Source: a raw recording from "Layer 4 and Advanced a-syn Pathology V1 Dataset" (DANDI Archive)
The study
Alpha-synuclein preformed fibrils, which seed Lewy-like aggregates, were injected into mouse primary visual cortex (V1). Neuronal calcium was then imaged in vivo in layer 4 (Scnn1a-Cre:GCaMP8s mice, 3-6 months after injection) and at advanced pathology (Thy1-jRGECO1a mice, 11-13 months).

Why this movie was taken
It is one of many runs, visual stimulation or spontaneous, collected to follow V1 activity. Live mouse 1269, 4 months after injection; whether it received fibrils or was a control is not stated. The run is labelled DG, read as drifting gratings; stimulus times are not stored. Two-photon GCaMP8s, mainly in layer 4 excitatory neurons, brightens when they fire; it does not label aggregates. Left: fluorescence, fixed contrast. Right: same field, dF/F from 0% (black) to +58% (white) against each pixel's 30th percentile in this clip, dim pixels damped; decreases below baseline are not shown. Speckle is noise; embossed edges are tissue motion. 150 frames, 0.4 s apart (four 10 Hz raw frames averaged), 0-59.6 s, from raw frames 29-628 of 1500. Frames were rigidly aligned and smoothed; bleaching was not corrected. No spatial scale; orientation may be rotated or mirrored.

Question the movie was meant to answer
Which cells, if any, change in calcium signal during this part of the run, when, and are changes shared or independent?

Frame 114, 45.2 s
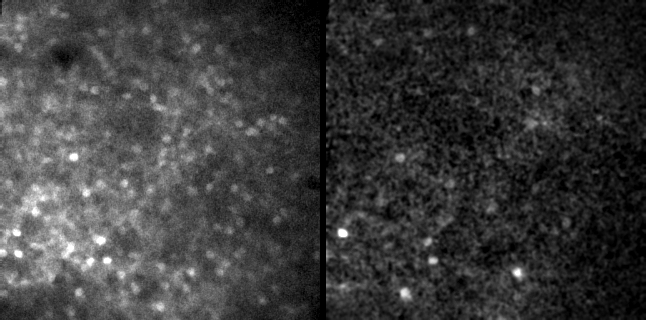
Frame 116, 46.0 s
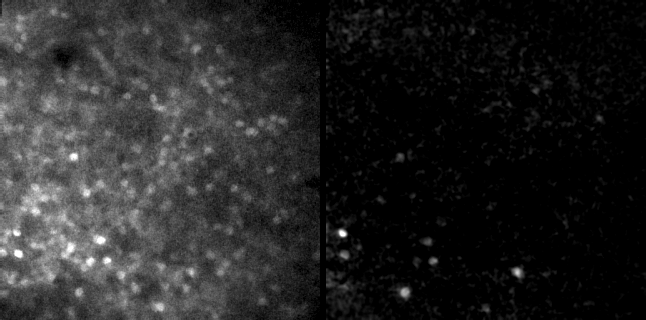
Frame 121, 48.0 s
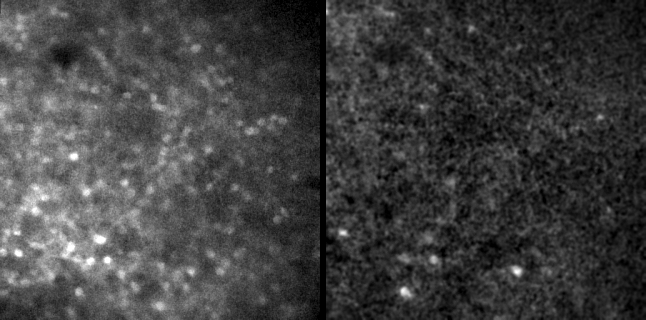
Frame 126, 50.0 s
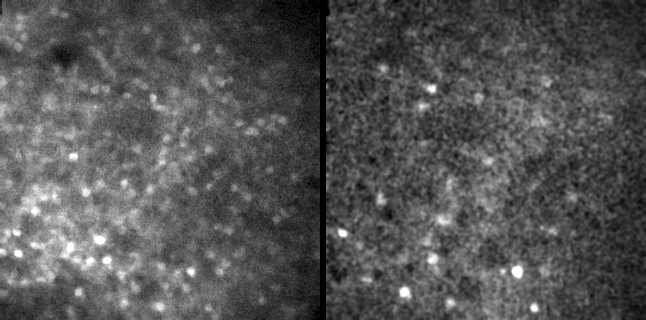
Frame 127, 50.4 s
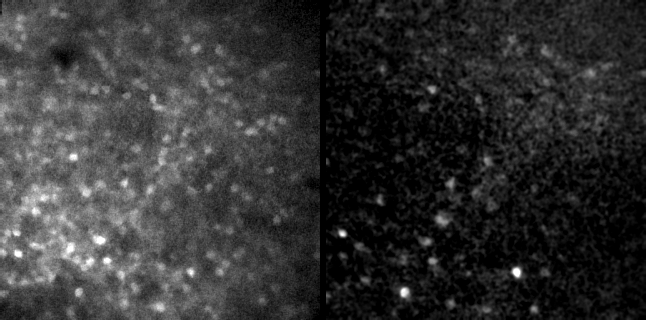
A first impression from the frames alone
The falling phase repeatedly leaves the dense-cluster side first and the far side last. Seen: at 45.6, 50.4 and 54.0-54.4 s the haze is already gone around the dense cluster while a residue remains on the side far from it; by the following sampled trough it is nearly gone everywhere. The same direction in three cycles is not what a uniform gain change would give. Inference: it could be a cortical travelling wave, retinotopically staggered visual drive, regional differences in neuropil decay, or a reproducible tilt of the tissue. The baseline percentile and damping of dim pixels may exaggerate it.

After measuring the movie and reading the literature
Haze seems to sweep away but mostly doesn't
The diffuse glow in this mouse visual cortex recording appears to fade first near the dense cell cluster in three cycles, but a model in which the whole field dims together, with one side sitting slightly brighter, gives delays just as long.

Tests that could not be run come first: raw 10 Hz timing, focus shift, retinotopy and stimulus times were not available. Every delay here is shorter than one 0.4 s averaged frame and is interpolated.

The diffuse glow in this layer 4 recording rises and falls across the whole field. In all three named falls the upper right of the dF/F panel stayed two to three times brighter than the cluster side for one frame, then both went near black (frames 115, 127, 136). The displayed pattern is therefore real.

As a repeated order of decay it does not hold. With cell bodies masked, all 25 tiles follow the rest at r of at least 0.85. At the display's zero level the far side trails by 0.24, 0.35 and 0.32 s. A model with no lag, fitted with each tested fall held out, gives 0.50, 0.23 and 0.16 s, and the real delays exceed its noise range in 0 of 3 falls. At half amplitude only 1 of 3 falls is clearly late; the next fall reverses, and two earlier falls reverse at zero level. Direction over 12 and 19 falls is random. The far side is in excess in 12 of 20 steep falls of the mean signal. Whole-clip lag is indistinguishable from zero, while implanted delays are recovered.

What differs is level: far-side troughs sit 0.06-0.10 dF/F higher late in the clip. One clip-wide baseline with negatives hidden can turn this into an apparent sweep. That hazard is in print (PMC10942589), as is broad V1 neuropil coherence with mild variation (PMC5519560). I put this account at about 70%; what makes the level differ is untested.

Several measurements go against it. Rebaselining each region on the late part removed the delay in at most 1 of 3 falls. The 45.2 s fall is late at 25% and 75% of its amplitude. The last-third gradient is borderline. At 50.4 s the upper right holds 0.151 where the in-sample no-lag model gives 0.080, and the held-out residual is +0.105 against an sd of 0.028; a subpixel shift occurs at the same frame. The model's intervals are wide, so a small true delay is not excluded.

In other movies 0 of 5 repeat the claim clearly. One other mouse has a consistent gradient with its brighter half earlier, cause untested; the same-mouse runs lean the other way if orientation is kept. Published slow waves at about 30 mm/s (PMC9722264) would cross such a field in tens of milliseconds (inferred, no scale).

The record reports nothing on this and no paper was found. What remains is one uneven fall in one recording.

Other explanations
(a) One-off regional activity at 50.0-50.4 s. For: held-out residuals +0.076 and +0.105 (sd 0.028), local-amplitude delays all positive. Against: 1 of 3 falls. About 45% for that one event; compatible with the main explanation.
(b) Tissue tilt or z-motion. For: about 0.3-0.5 px shift between frames 126 and 127 and lower similarity in the lower-right tile at 48-51 s; far-near difference correlates with tile similarity (r 0.21-0.38) and weakly with shift (|r|<=0.30). Against: similarity ordinary at frames 115 and 136-137. No z reference, so the deciding test cannot be run. About 15% as main cause.
(c) Travelling wave. For: two falls late at more than one amplitude fraction, and a consistent gradient in one other movie. Against: no consistent direction in 12 and 19 falls; 0.2-0.35 s over one field is slower than published 30 mm/s slow waves (scale inferred). About 4%.
(d) Retinotopically staggered drive: stimulus times and retinotopy absent, untested; inconsistent direction. About 5%.
(e) Slower regional neuropil decay: half-fall equal at 53.6 s and reversed at 56.8 s. About 4%.
(f) Raster timing: at most 0.1 s over a 10 Hz frame (inference); cannot alone give 0.3 s.

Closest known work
Nearest: PMC10942589 (opened at passages): says a stationary, spatially graded source can cross a detection threshold progressively later and be mistaken for a wave. Same logic. Differs: mainly EEG simulation and turtle cortex, sequential modules.
PMC5519560 (opened at passages): two-photon V1 layer 2/3 neuropil, coherent to at least 200 um, correlation falling about 11%. Same: near-uniform glow with mild regional variation. Differs: layer, indicator, no fibrils.
PMC9722264 (opened at passages): calcium slow waves about 30 mm/s in mice, wide-field; differs in scale and direction consistency.
PMC8643497 (opened at passages): fibril seeding, S1 layer 2/3 activity and whisking-related synchrony; no wave result in the passages read.
Nothing is left as new except one unexplained uneven fall at 50.0-50.4 s.

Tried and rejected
Tile lag regression, plane fits to half-amplitude and zero-crossing times, block bootstrap, implanted delays (recovered), rebaselining (removed the delay in at most 1 of 3 falls), in-sample and held-out zero-lag models, steep-step sign counts, local shift and similarity, five other movies. Motion tracking failed in a check (software error) and was redone in a check. Could not be run: raw 10 Hz timing, z-shift, retinotopy, stimulus alignment.
Data handling: 4-frame averaging (0.4 s) is coarser than all the delays, which are interpolated; the 30th-percentile baseline, hidden negatives and dim-pixel damping can by themselves produce the displayed order; the excerpt (600 of 1500 frames) sets that baseline. Rigid alignment leaves subpixel motion.

